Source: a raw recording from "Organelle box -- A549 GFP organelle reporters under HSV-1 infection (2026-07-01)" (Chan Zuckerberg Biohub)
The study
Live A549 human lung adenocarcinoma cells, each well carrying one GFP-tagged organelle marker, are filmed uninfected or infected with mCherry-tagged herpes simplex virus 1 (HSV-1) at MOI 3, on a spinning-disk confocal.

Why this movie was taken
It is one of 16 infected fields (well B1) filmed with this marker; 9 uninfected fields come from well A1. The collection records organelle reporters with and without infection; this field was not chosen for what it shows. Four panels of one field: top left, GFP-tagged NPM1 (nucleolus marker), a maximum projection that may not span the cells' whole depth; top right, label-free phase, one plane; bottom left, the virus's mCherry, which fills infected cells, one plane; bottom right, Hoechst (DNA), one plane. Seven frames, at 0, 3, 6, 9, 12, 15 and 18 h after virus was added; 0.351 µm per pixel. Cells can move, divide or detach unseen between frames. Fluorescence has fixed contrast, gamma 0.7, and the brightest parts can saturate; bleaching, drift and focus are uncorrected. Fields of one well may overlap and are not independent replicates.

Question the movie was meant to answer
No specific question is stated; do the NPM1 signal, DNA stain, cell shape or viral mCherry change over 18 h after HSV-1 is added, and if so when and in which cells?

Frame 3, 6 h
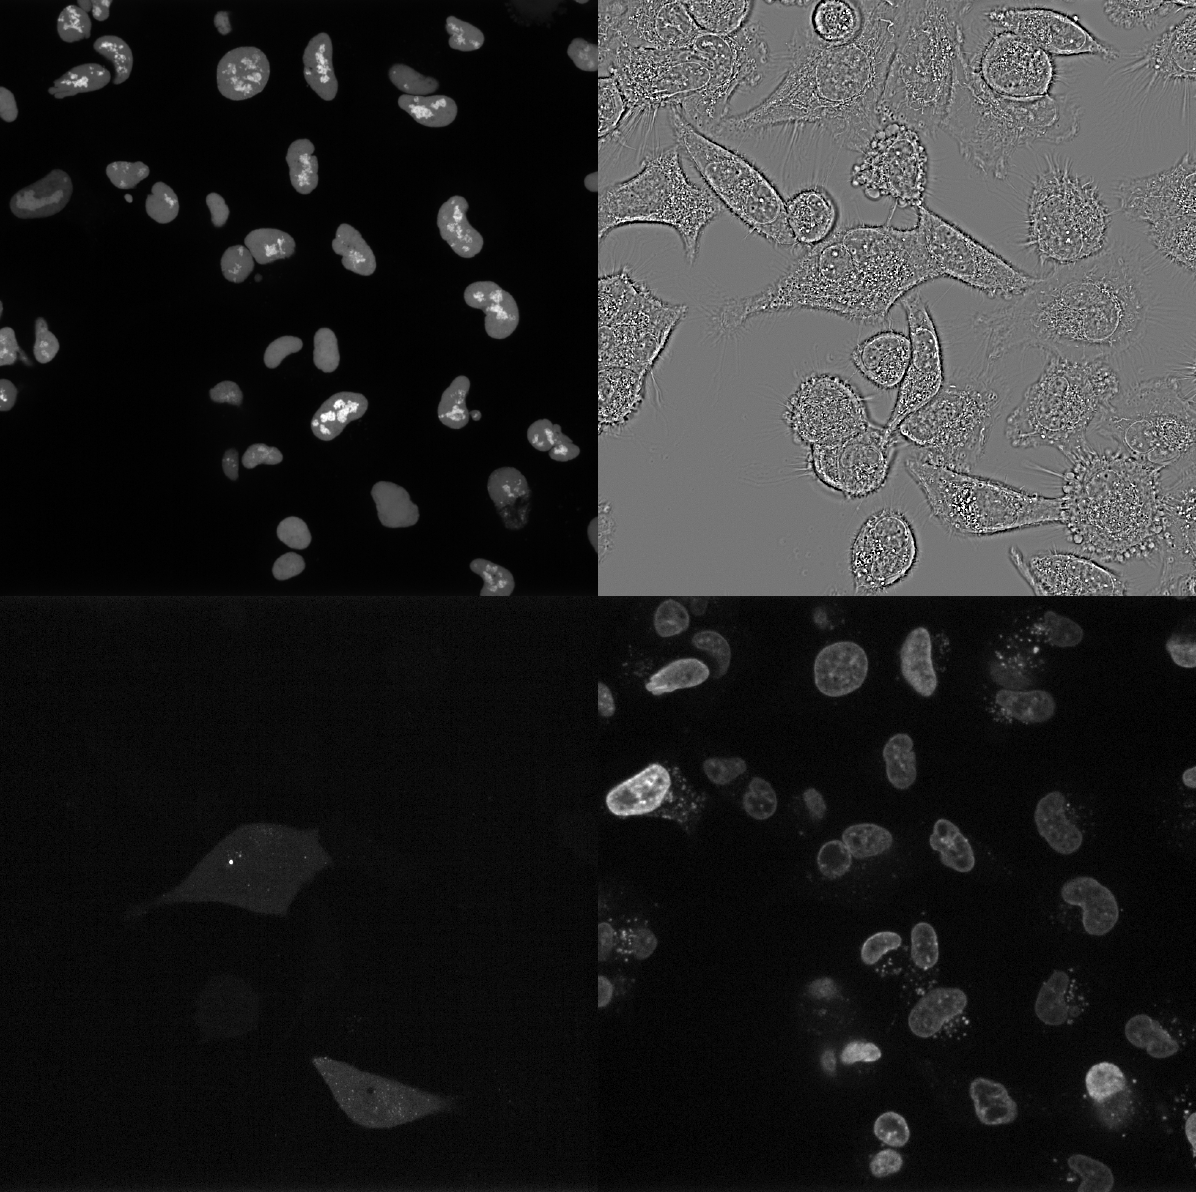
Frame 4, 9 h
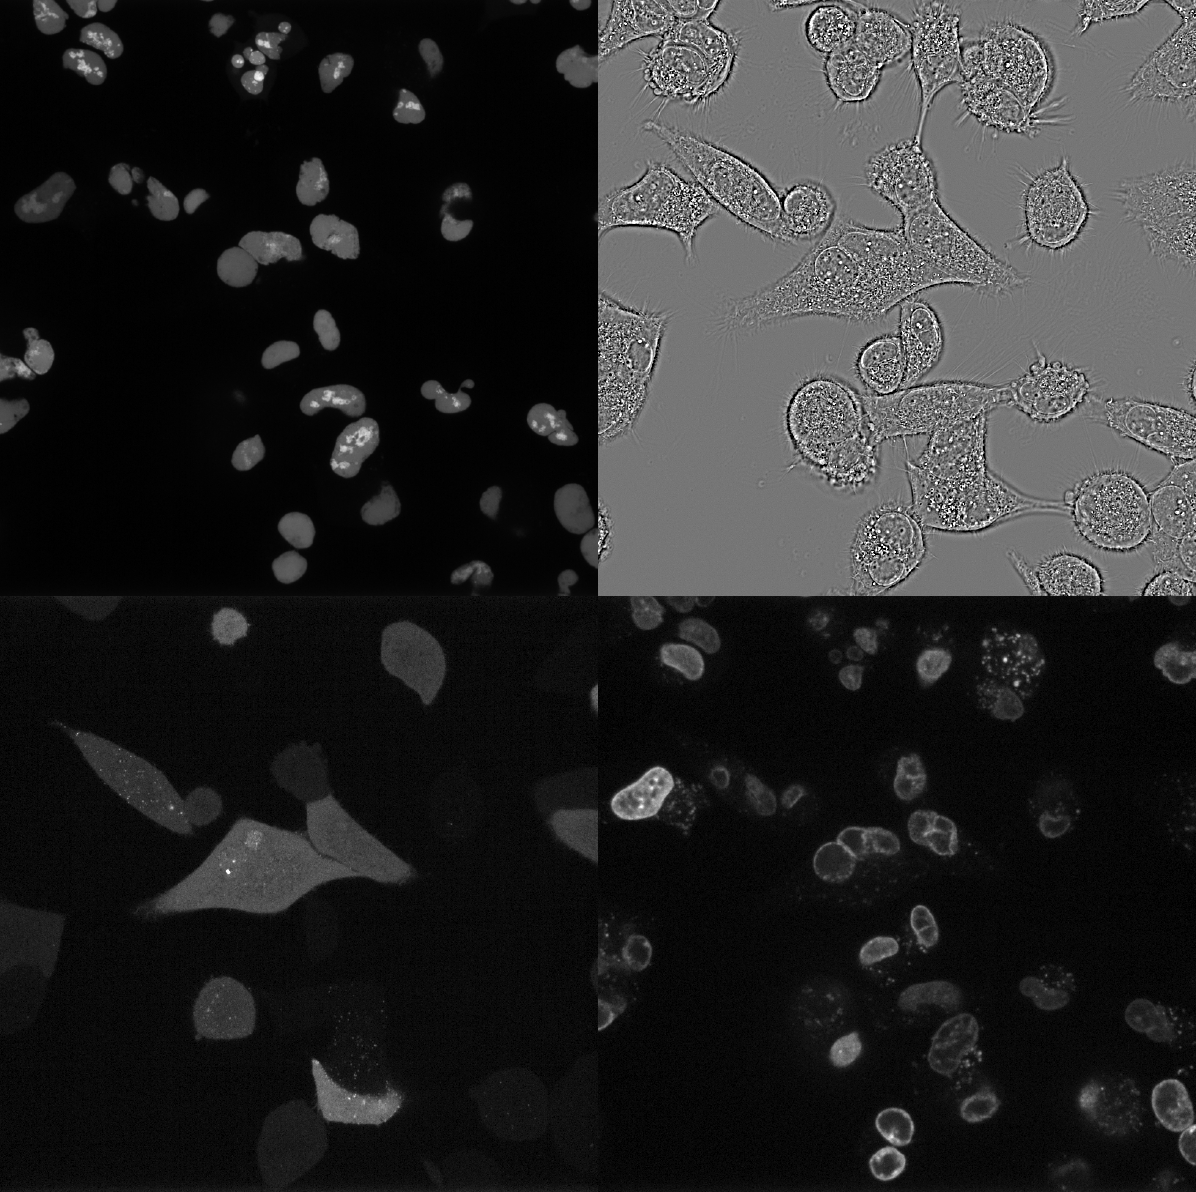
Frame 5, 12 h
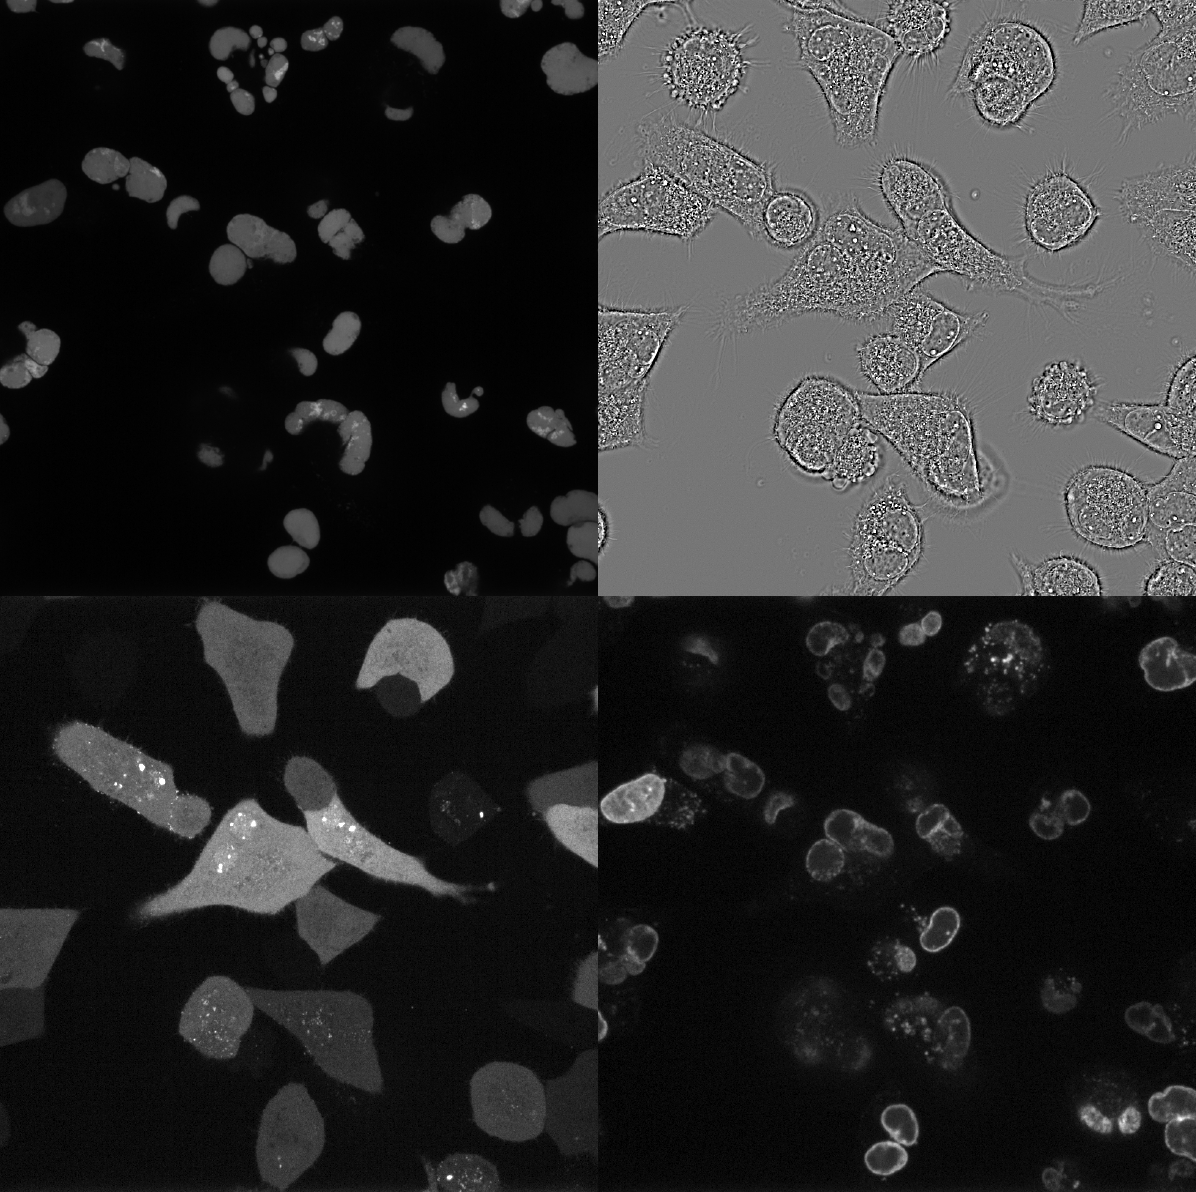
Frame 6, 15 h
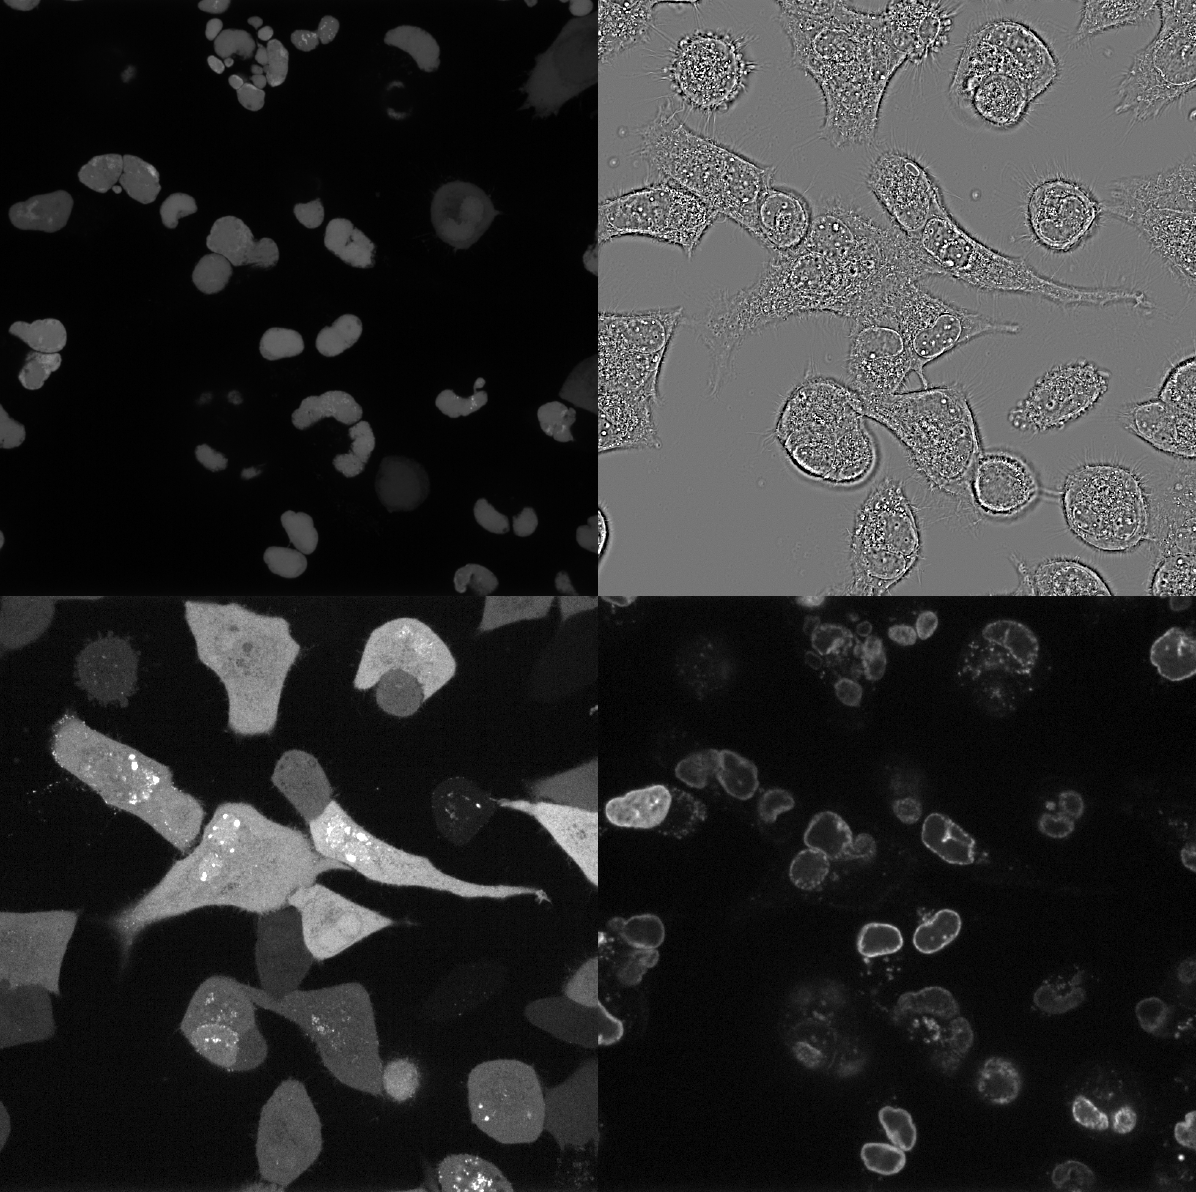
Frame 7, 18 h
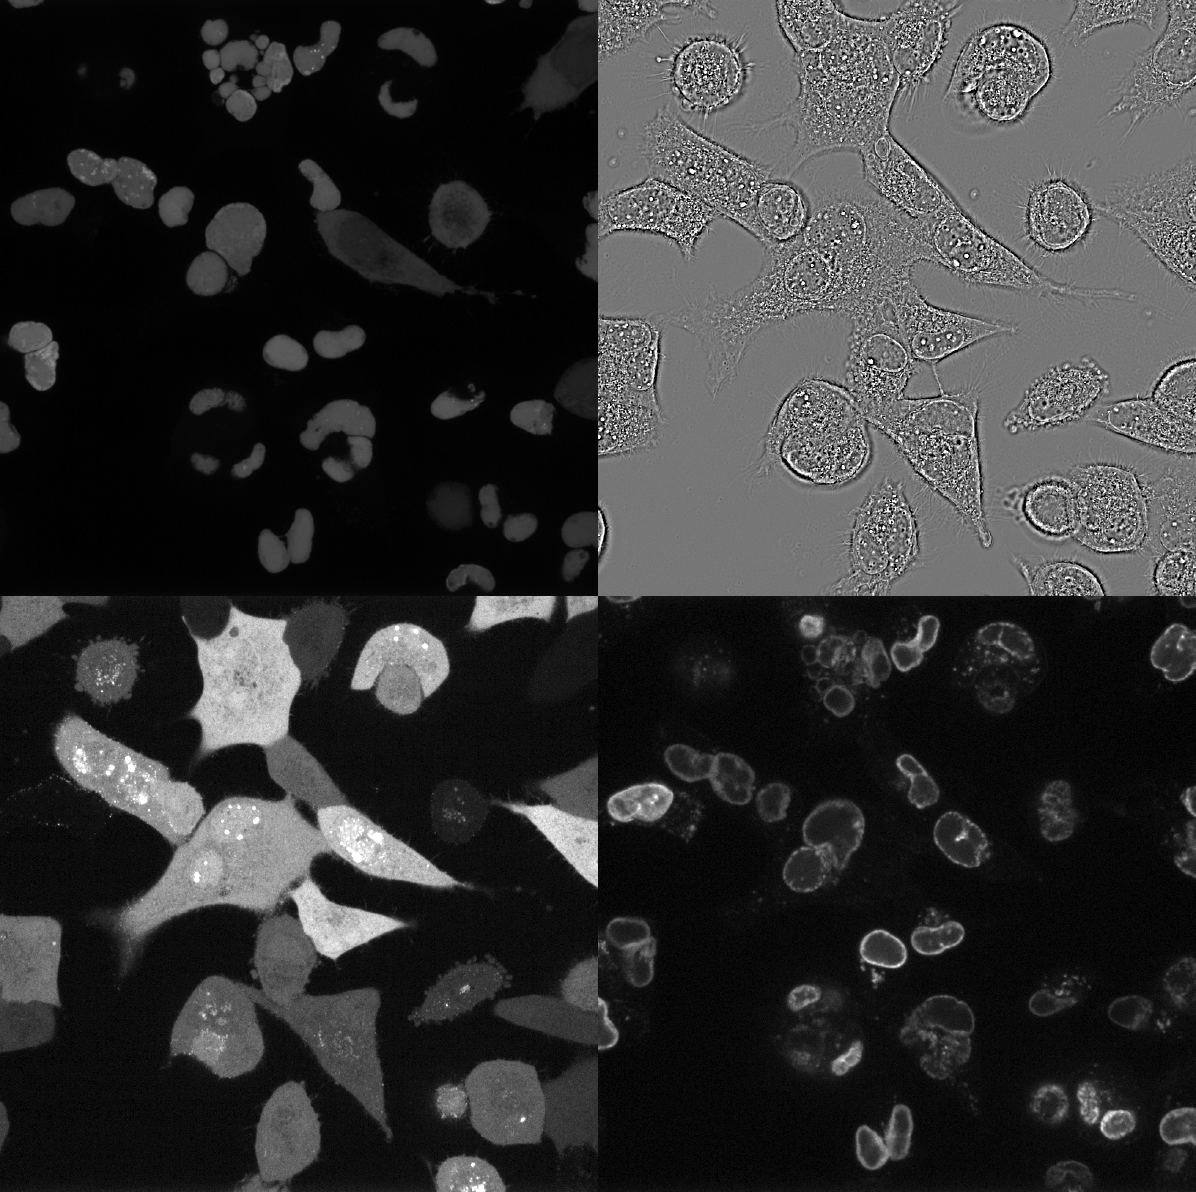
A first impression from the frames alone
NPM1 escapes into the cytoplasm at very different reporter levels while Hoechst still outlines nuclei. Frames: NPM1 fills whole cells at 15-18 h. The spindle cell switches between 15 and 18 h, its nucleus falling below its cytoplasm while the cell stays spread and Hoechst looks interphase-like. Other cells with stronger or weaker mCherry keep NPM1 nuclear. Inference: an all-or-none loss of the nuclear barrier or of import is more likely than gradual export. NPM1 lower in the nucleus than in the cytoplasm is more than simple equilibration would predict, unless chromatin or viral compartments exclude it or it is actively exported. Occasional uninfected cells also show NPM1 throughout the cell, so it may be a general stress or death step.

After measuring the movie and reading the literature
Nuclear protein floods cytoplasm late in herpes infection
In three filmed fields from one herpes-infected well, about 15 cells showed the mainly nuclear protein NPM1 spread through the whole cell by 18 hours, 9 of them with the nucleus still clearly outlined by DNA stain, but the cause was not tested.

The cause of this event cannot be tested here: no import cargo, inert nuclear protein, lamina or death dye was filmed. What is seen is a change in where NPM1 sits.

NPM1 first becomes diffuse within infected nuclei, then in some cells fills the whole cell. By eye I count 15 such cells at 15-18 h in three infected fields of one well, against about 88 nuclear objects; 9 of 15 keep a clear Hoechst rim. In 5 of 5 cells measured before and after, nuclear GFP fell two- to four-fold within one or two frames. The clearest is the spindle cell: cytoplasm at background at 15 h despite strong mCherry, full at 18 h. That, and the corner cell with almost no mCherry, exclude bleed-through. The maximum projection cannot make such a rise.

Uninfected fields also show whole-cell NPM1, in mitotic cells, sister pairs, and two granular or blebbing cells. None has a rimmed nucleus, but a marginated rim is itself an infection effect, so that zero is partly built in. Six of the 15 infected cells lack a clear rim and could be the same dying or dividing states.

Several measurements limit the reading. All-or-none fails: a B_1_12 cell shows a faint cytoplasmic rise at 15 h before full mixing, the round cell is halfway at 15 h, and another is partial at 18 h. The 3-h sampling can make a gradual change look like a switch. Nucleus below cytoplasm is clear in the corner cell, weak in the spindle and absent in B_1_12 right; projection or exclusion by viral compartments is enough. Projected GFP is conserved in the B_1_12 pair, conserved in the spindle only with a hand-placed cut, and falls in the round cell. Nuclear mCherry does not fall in the five followed cells, against gross lysis, but a B_1_3 spindle cell does lose mCherry. mCherry ranges of affected cells and retained nuclei overlap (19-628 and 47-736 in the main movie); the very brightest were retained, and no statistics were made.

My best guess, about even odds, is late failure of the nuclear barrier. The nearest paper opened, PMC6584977, shows dilated pores, protruding nuclear matrix and possible envelope breakdown at 12-16 h in fixed HSV-1-infected Vero cells. NPM1 redistribution by UL24 is also known. What remains new is the live, single-cell view of NPM1 leaving the nucleus in A549 cells; the dataset has no paper. An NLS reporter, a large inert nuclear protein and a death dye at minutes-scale sampling would decide between barrier failure, import block and dying.

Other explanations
1. Import block or active export of a shuttling protein (about 20%). Would give nucleus below cytoplasm without a barrier defect, as in the corner cell. Against: other cells reach about 1:1. Not excluded.

2. Early dying step before or during membrane failure (about 25%). For: the shrunken cell; loss of mCherry in the B_1_3 spindle; the uninfected A_1_4 cell, rounded at 9 h, then granular with whole-cell NPM1 to 18 h. Against: the main spindle and corner stay spread and nuclear mCherry does not fall. Early apoptosis is not excluded.

3. Mitosis or mitotic exit (under 5% for the 9 rimmed cells; open for some of the other 6). Accounts for most uninfected cases.

4. Artefact (under 2% for the spread itself). Bleed-through: the spindle had raw mCherry 175-183 with GFP at background at 15 h, and the corner has almost no mCherry. Saturation: no GFP pixel at 254 or above from 9 h on. Focus, bleaching, scaling: other nuclei in the same frames stay bright. A projection cannot raise a spread cell's cytoplasm from raw 3 to 31-38.

5. Nucleus below cytoplasm as a projection or exclusion effect. The projection may miss the nuclear mid-plane and favours thick cytoplasm; viral compartments and chromatin can also exclude NPM1. Neither needs active export. mCherry (small, single plane) is not a matched control.

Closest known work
PMC6584977, nearest (opened; passages): HSV-1 in Vero cells; pores dilate up to 400 nm, nuclear matrix protrudes, possible membrane breakdown at 12-16 h, pore dilation facilitated by Us3. It cites earlier reports of envelope breakdown in HSV-1 and related viruses, which I did not open. Same: late loss of envelope integrity. Differs: fixed cells, electron microscopy, another cell type; in the passages read, no whole-cell release of a nuclear protein.

PMC3019417 (opened in full): UL24-dependent redistribution of B23 (NPM1) in HSV-1; nucleolin disperses throughout the nucleus. Same protein and virus; no cytoplasmic release described.

PMC10535440 (opened, passages): UL24 disperses nucleolin in the nucleoplasm at 18 h; fixed cells.

PMC13506004 (opened, passages): early (3 h) nuclear DNA blebbing through envelope breaks, without viral gene expression; different cargo and time.

PMC6107581 (opened, passages): ESCRT-III and inner nuclear membrane integrity; no leakage assay in the passages.

PMC4704560 (abstract only): NPM1 binds HSV-1 US11.

Left as new: the live-cell view of NPM1 leaving the nucleus in single infected A549 cells, with intermediates. The mechanism is not new and not tested here.

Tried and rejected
- Automated nucleus/ring masks merged neighbours (spindle 15 h, central two-nucleus cell) and rings included background, so discs were used for ratios. One spindle cytoplasm disc (1) missed the cell and was dropped.
- Dim-GFP area separates wells at 18 h (infected 4.7-8.3% of the field, uninfected 0.2-2.3%) but not at 12 h (infected 0-2.1%, uninfected 2.0-3.7%), because of mitosis. Hoechst shape was needed.
- A check's "leaked" list includes dim or edge pieces of ordinary nuclei (for example main 45,207 and several B_1_12 and B_1_3 entries); only cells checked by eye are counted.
- Nuclei of one multinucleate cell leaking at different times: dropped, overlap not resolvable.
- mCherry as inert control for exclusion: dropped, unmatched in size and plane.
- No frequency test: fields may overlap, one well per condition, objects include fragments. No further test could be run on these data for barrier, import or death.

